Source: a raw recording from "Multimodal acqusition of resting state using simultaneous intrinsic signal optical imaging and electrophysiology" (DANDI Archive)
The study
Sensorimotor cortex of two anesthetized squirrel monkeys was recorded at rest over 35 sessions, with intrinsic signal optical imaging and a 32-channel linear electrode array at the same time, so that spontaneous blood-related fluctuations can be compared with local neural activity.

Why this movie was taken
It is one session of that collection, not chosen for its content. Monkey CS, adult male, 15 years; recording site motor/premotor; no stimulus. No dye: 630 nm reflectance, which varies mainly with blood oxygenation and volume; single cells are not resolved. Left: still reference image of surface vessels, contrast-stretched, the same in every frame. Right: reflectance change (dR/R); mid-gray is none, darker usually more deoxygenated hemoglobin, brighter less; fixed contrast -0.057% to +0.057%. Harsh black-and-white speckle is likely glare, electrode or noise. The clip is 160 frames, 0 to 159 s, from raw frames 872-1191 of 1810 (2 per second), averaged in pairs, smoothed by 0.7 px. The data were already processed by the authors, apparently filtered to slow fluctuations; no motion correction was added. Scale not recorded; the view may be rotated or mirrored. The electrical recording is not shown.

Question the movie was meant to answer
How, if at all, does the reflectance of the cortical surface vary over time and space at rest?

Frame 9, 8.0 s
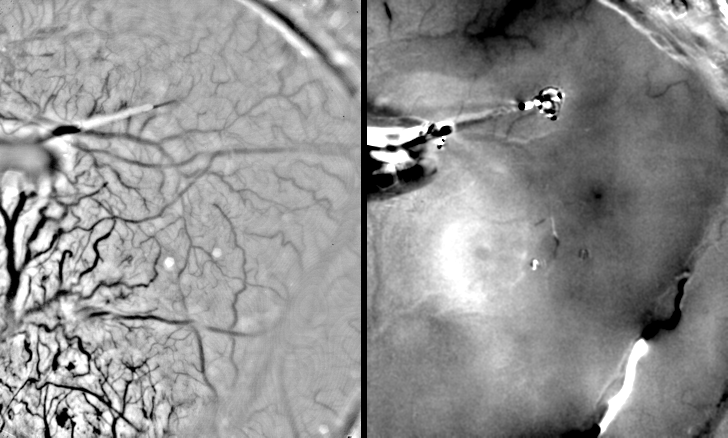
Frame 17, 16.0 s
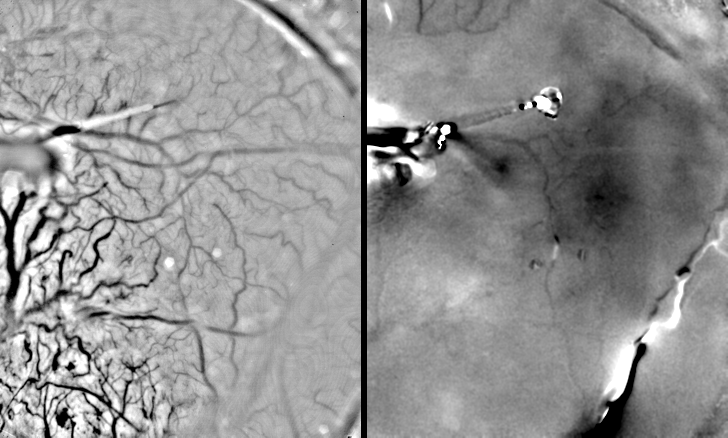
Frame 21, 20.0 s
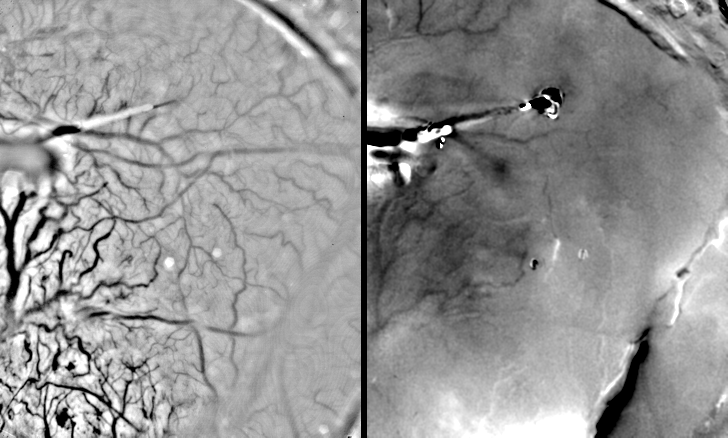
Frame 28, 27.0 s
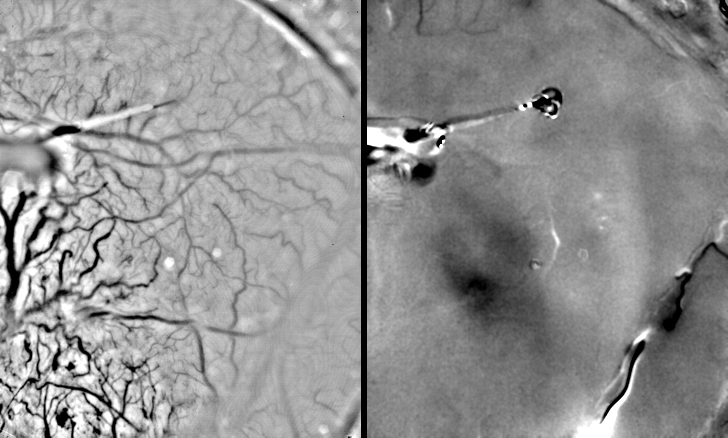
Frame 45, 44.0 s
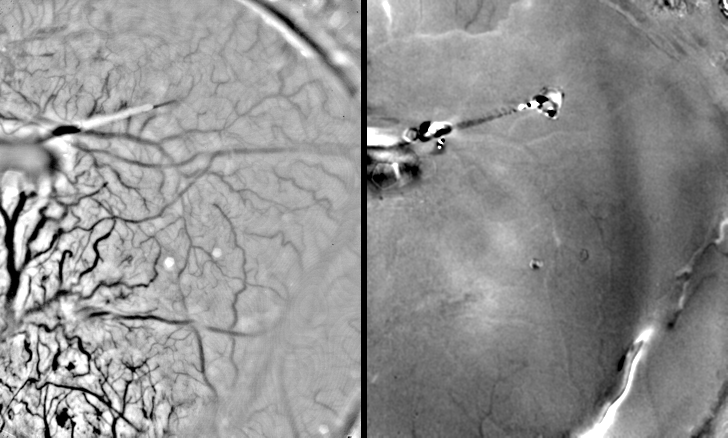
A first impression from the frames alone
Sign boundary travels along the thin branch toward the shaft, including an early cycle the notes did not count. Adjoining stretches of one vessel carry opposite signs and the boundary moves. Darkness lies below the bend at 77-81 s, at the bend at 83 s, above it at 86-90 s and farther toward the shaft at 95-97 s, with brightness following behind. Sampled frames show a similar order earlier: dark at the bend at 9-13 s, dark above with bright below at 16-18 s, bright at and above the bend by 27 s, and a new dark stretch below at 31 s. After 104 s the order partly repeats. The vessel absorbs only weakly in the reference image, which fits an arteriole, though identity is unproven. Travelling vasomotion is known, but opposite signs within such a short stretch would imply a short wavelength or a phase jump at the bend.

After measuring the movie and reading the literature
Brightness fronts creep along one brain-surface vessel segment
In one anesthetized squirrel monkey, a short stretch of a thin brain-surface vessel brightens and darkens about every 20 to 40 seconds out of step with the stretch beside it, and in one recording 6 of 9 changes crept along it in one direction, although whether this is true travel and what causes it remain unsettled.

Surface arteries of the brain slowly tighten and relax at rest, a rhythm called vasomotion. The first reader saw adjoining stretches of one thin branch carry opposite brightness, with the boundary creeping toward the shaft.

The limits come first. The direction is significant over the whole clip (p = 0.032) but not when 76-110 s is left out (p = 0.38), and the same test passes in 6 of 54 control windows on other vessels, about twice the expected rate. Antiphase over the whole main clip is not significant (p = 0.07). Diameter, flow and a second wavelength, which would settle the cause, cannot be obtained from these files.

What is seen is still clear. I traced the vessel, subtracted the tissue beside it and plotted brightness against distance and time. A segment about 32 px long, from the left-spur junction to the bend where another branch joins, fluctuates much more than the rest. From 76 to 82 s it is bright while the stretch below is dark; then the signs swap. Of nine fronts in this segment, six run toward the shaft, two away and one neither. The early cycle named by the reader is among the six. The two that run away, at 46-70 s, vanish after image motion is regressed out. The pattern is not one wave along the branch, since stretches beyond both ends keep other timing.

Two standing segments that mix could imitate a moving boundary. Surrogates built that way match the front count, though less often the phase spread (p = 0.012). Travel is favoured only modestly.

The same vessel appears in a second recording, rec_16217856. The same segment is again strong and is antiphase to the stretch below (r = -0.72, p = 0.001), falling to r = -0.45 after motion regression. Ten of 14 fronts run the same way, but the direction index is not significant and the preference is lost after regression, which removes half of the variance. There, standing blocks fit better. The electrode sits elsewhere, so it is an unlikely cause.

Symmetric cross-profiles argue against sideways motion. Averaging pairs of frames and 0.7 px smoothing are too fine to create 5-14 s delays across 30 px (inference). The clip covers 320 of 1810 raw frames, so cycle choice matters; clipping touches 5.2% of samples; the authors' filtering is unrecorded.

I infer local vasomotion of a probable arteriole. Propagating vasomotion, including neighbours running in opposite directions, is known in mice, and phase gradients in human cortex. What is left is opposition within one primate vessel, near branch points, in one animal.

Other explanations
1. Standing segments with different timing that mix near the bend, with no true travel. About 25%, and the better reading of 856, where boundaries look fixed and direction is not significant. For: front counts match standing surrogates (p = 0.41); leave-out p = 0.38. Against: gradual phase over 20 px, p = 0.012-0.032.
2. Image motion or focus change. About 13%. For: landmark displacement correlates up to about 0.6 with the signal below the bend; regression removes 30% and 51% of variance, the reversal, the significance of antiphase in the second half of 856, and the direction preference in 856. Against: even profiles and opposite signs within one vessel; local displacement fits explain only 3-18% of the signal. Regression can also remove real shared vascular signal (inference).
3. Blood content or oxygenation carried by flow. About 5%. A front taking 5-14 s to cross 30 px seems slow for blood, though scale is unknown (inference).
4. Processing artefact. About 2%. A per-pixel temporal filter makes signs alternate in time but not neighbours lag (inference); the authors' exact processing is not recorded.

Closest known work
Nearest opened: PMC12361817 (passages). Its introduction says about one third of mouse cortical arterioles show propagating vasomotion, at hundreds of micrometres per second, and that neighbours may be independent or run in opposite directions (citing Munting 2023, Broggini 2024). Same: slow local propagation, variable direction. Differs: awake mouse; opposition between arterioles. Left as new: opposition between adjoining stretches of one primate vessel, changing at or near branch points.
PMC12715225 (passages opened): anesthetized rat; vasomotion as a travelling wave along surface arteries, 4.1 mm/s in one animal. Differs: fast, long-range, proximal branch leading.
PMC6099526 (passages opened): human cortex; oscillating regions with phase varying by up to about a period, about 1 mm/s. Differs: regions, not one segment.
PMC10581232 (Munting) and PMC11257831 (Broggini): requested, not in the open collection, not read.

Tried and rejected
- First match to 856 (score 0.25) was false; its kymograph was discarded after registration with rotation.
- Sloping-front counts as proof of travel: rejected (p = 0.41).
- One wave along the whole branch: rejected; direction tests below the bend are null at s 118, 130, 170 and 210, with an opposite index at s 150 (-0.10, p = 0.01).
- A consistent direction: rejected on raw data, and the reversal itself is motion-sensitive.
- Sideways displacement as the main cause above the bend: disfavoured by even profiles. At s 136 and beyond profiles are only 0-47% even, so signals there are weak evidence.
- Search for an antiphase precedent: not run, search limit reached.

